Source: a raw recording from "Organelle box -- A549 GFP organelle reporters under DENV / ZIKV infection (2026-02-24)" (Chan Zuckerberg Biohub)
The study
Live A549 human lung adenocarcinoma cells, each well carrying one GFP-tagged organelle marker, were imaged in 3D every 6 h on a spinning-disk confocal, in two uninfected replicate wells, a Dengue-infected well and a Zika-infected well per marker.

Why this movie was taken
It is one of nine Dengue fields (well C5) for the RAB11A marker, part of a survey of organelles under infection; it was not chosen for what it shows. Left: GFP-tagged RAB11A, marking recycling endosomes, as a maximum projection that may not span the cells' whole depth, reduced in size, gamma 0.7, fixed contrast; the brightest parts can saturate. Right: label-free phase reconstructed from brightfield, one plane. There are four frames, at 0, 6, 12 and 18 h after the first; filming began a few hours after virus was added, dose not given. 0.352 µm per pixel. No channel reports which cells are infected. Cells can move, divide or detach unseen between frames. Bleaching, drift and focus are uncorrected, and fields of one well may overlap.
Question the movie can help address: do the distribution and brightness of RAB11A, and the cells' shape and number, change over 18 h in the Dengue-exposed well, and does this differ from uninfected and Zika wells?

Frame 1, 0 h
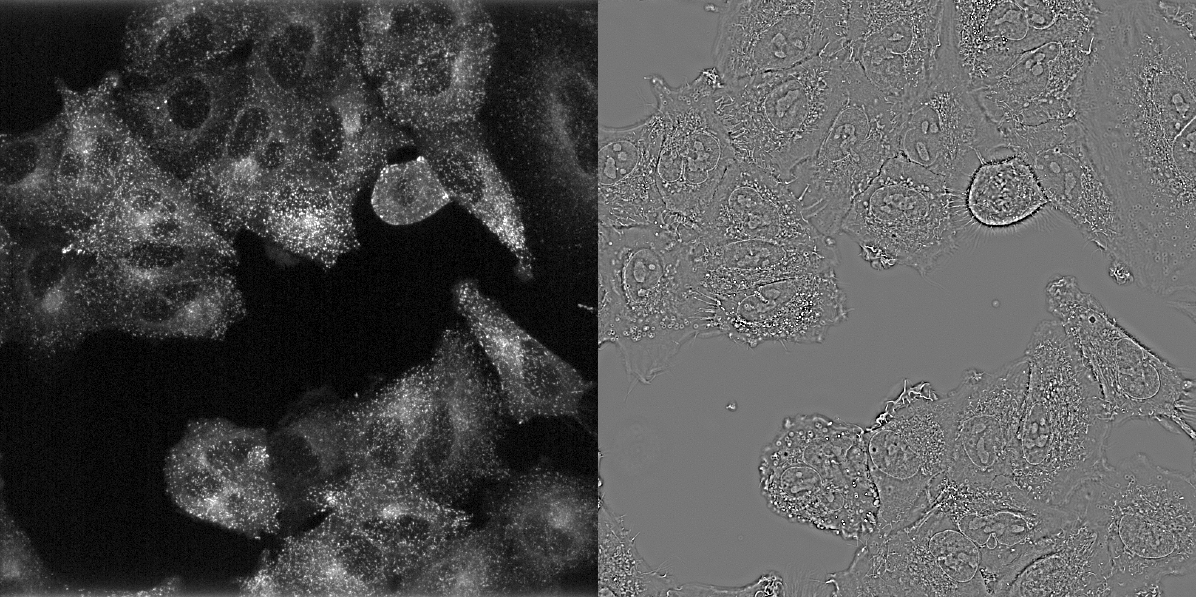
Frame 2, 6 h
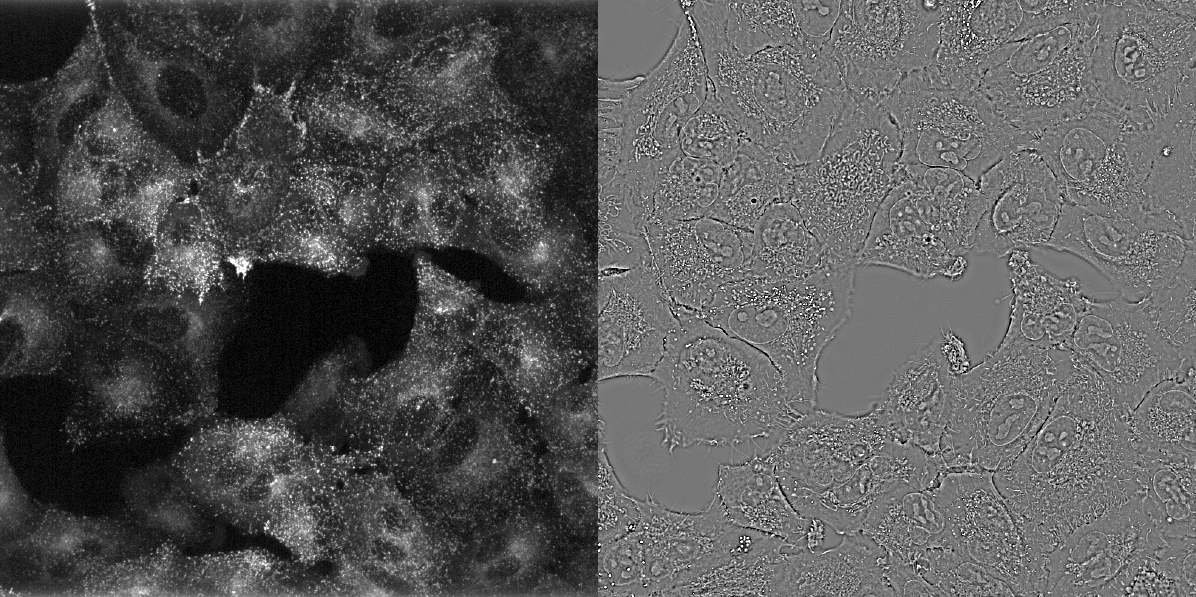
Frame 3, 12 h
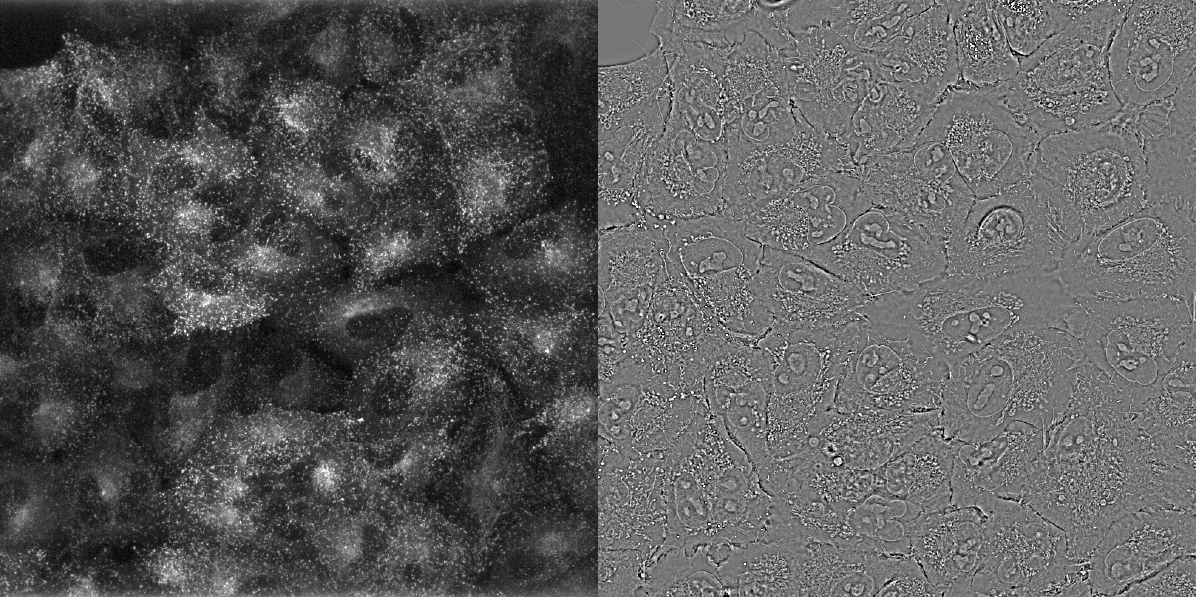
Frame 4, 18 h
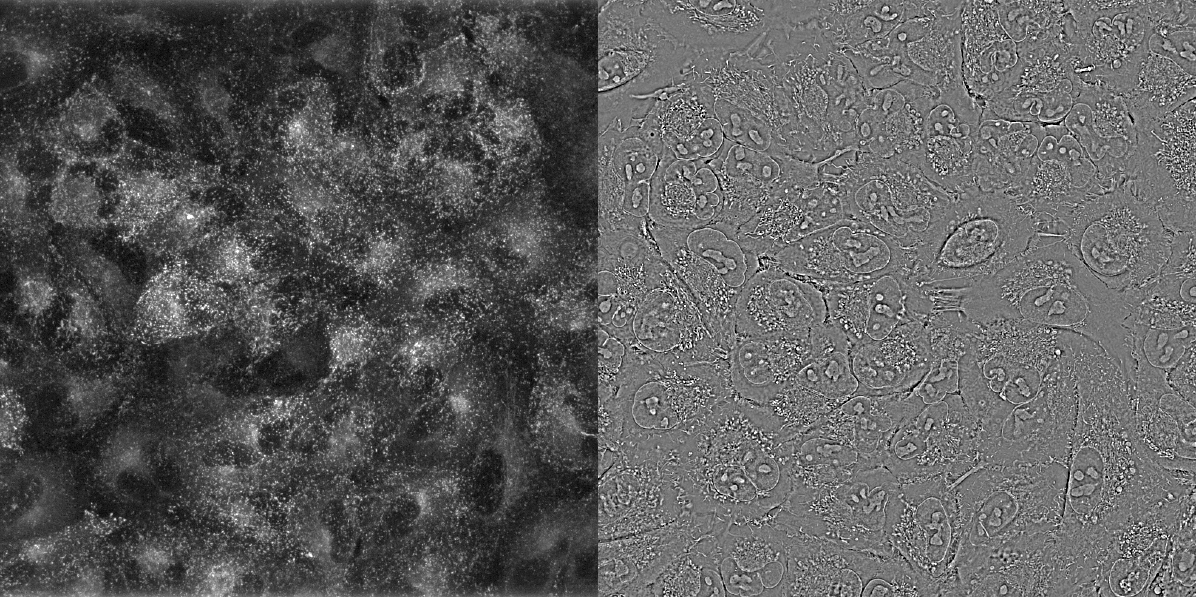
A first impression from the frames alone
Nuclei bend around a compact organelle zone that RAB11A often overlies. Seen: more nuclei become notched, lobed or crescent-shaped around a granular juxtanuclear zone, commonly with a RAB11A patch above it. Known, as recorded in the notes: Dengue and Zika can gather ER beside the nucleus, and concave nuclei are described for Zika (PMC8699624), with mature Dengue compartments only at 48 h. Inference: early viral ER remodelling is possible, but density rises in the same interval and crowding or centrosomal packing could indent nuclei. The change needs a test of whether RAB11A is inside, around or merely projected over the zone.

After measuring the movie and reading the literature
Nuclei bend around organelle clusters in virus-exposed wells
At 18 h, 39 of 95 scored nuclei in two fields of one Dengue-exposed well were notched or curved around a granular clump, against 5 of 84 in three uninfected fields; whether those cells were infected is untested, the shape is already described for Zika, and the RAB11A patch over the clump is seen in uninfected cells too.

No test here ties a bent nucleus to infection: there is no infection, ER or centrosome channel, one well per virus, and one scorer. What follows is a difference between fields, with its cause inferred.

A spread A549 cell normally has a smooth oval nucleus. In this Dengue-exposed field many nuclei are, by 12 to 18 h, notched, heart-shaped or curved around a compact granular clump; a few are already lobed at 0 h. The phase image is one reconstructed plane showing the nuclear envelope, so a maximum projection cannot have created the notches. A focus or cell-height difference could make them easier to see: phase is sharper in virus fields at 18 h.

In shuffled, unlabelled tiles, concave nuclei were 4/31 Dengue and 3/62 uninfected at 0 h, 18/55 and 5/83 at 12 h, and 39/95 and 5/84 at 18 h. One Zika field went from 1/24 to 10/31 and then 7/24, so it rose but did not keep rising. In tiles with 10 to 14 evaluable nuclei, Dengue at 18 h gave 35/86 and uninfected at 12 and 18 h gave 4/42, which argues against crowding, although nuclei per tile is a rough proxy. Twelve tiles went unscored, including three of four from the main movie at 0 h, and all 18 h fields had been seen before scoring.

RAB11A does overlie the clump: 2.13 and 2.41 times the field median in two Dengue fields, above a random-shift null. Hand-picked juxtanuclear zones in three uninfected fields gave 2.19, 1.41 and 2.46. This is the normal place of the recycling compartment (established knowledge), and there is no sign of special recruitment. Because GFP is a maximum projection, whether RAB11A lies inside, around or above the zone cannot be told.

The most likely cause, about 70%, is known flavivirus reorganisation. In Zika-infected SNB19 cells the nucleus becomes concave and bean-like beside the viral compartment, which gathers around centrosome and Golgi; DENV-2 makes a similar compartment, mature at 48 h (PMC8699624). ER converges beside the nucleus in Zika and DENV infection, and perinuclear ER signal rises within 20 h of live DENV imaging. The 48 h figure speaks against an advanced compartment here, but the time after infection is not given. What is left as new is a label-free count in living A549 cells.

Blind scoring by a second person across several wells, with dsRNA or NS3, ER and pericentrin staining, would settle it.

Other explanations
1. Crowding, about 10%. For: 51 and 44 evaluable nuclei in Dengue fields at 18 h, 33 in U1_4 (all four tiles each). Against: in tiles of 10-14 nuclei, 35/86 Dengue v 4/42 uninfected; Zika 7/24 with only 24 evaluable nuclei. True density was not measured.

2. Focus or cell height making contours more visible, about 10% as the main cause and a likely contributor. For: sharper phase in virus fields. Against: 0 h rates do not differ significantly, and 79/84 evaluable uninfected nuclei at 18 h were judged not concave. Focus was not corrected or tested.

3. Well difference or general stress unrelated to virus replication, about 10%. Two uninfected wells agree and two virus wells agree, but each virus has a single well.

4. Pre-existing lobed or multinucleate A549 cells: accounts for cases at 0 h (4/31 Dengue, 3/62 uninfected, 1/24 Zika) and in controls, not for the rise.

5. RAB11A recruited to a viral compartment: not supported; enrichment is 2.13 and 2.41 in Dengue and 2.19, 1.41 and 2.46 in uninfected fields.

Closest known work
Nearest: PMC8699624 (opened). Same: in Zika-infected SNB19 cells ER condenses into one compartment beside the nucleus, associated with centrosome and Golgi, and the nucleus is "typically distorted into a concave 'bean-like' shape"; mature compartments in 23% of infected cells at 12 h and 79% at 24 h; DENV-2 forms similar compartments (caption of Figure 1f,g suggests images of it). Differs: fixed astrocytoma cells, DENV mature at 48 h; the passages read give no RAB11A result and no concavity rate for Dengue. Left as new: only a label-free count in living A549 cells.

PMC10754076 (opened): live Zika ER clusters converge beside the nucleus, and DENV also; no nuclear denting in the passages returned.

PMC9640912 (opened): perinuclear ER signal rises over 20 h of live DENV imaging; no nuclear deformation in the passages returned.

PMC13288479 (opened, keyword search only; abstract): Zika and West Nile vesicles cluster on one side of the nucleus in A549, with aggresomes; words for nuclear indentation gave no match.

PMC10766649 (opened): SUN2 links nucleus and cytoskeleton in flavivirus replication, including A549; no nuclear-shape passage found.

PMC12968617 (abstract only): vimentin shrinks into a cage in DENV and Zika infection.

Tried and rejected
Whole-field texture and GFP heterogeneity: texture heterogeneity falls in every field as gaps close (Zika rises again at 18 h), and GFP heterogeneity falls overall, so neither isolates the effect. Mean texture is higher in virus fields at 18 h (30.7 and 32.9 Dengue, 31.3 Zika; 26.7-28.9 uninfected) but cannot be separated from focus. A RAB11A-specific change was rejected because controls show the same enrichment. No automatic nuclear outline or solidity was measured: concavity rests on eye scoring. Viewing of the last tiles and of paired crops failed at the picture limit. Two decoded folders already on disk were left unused to stay within five opened movies.

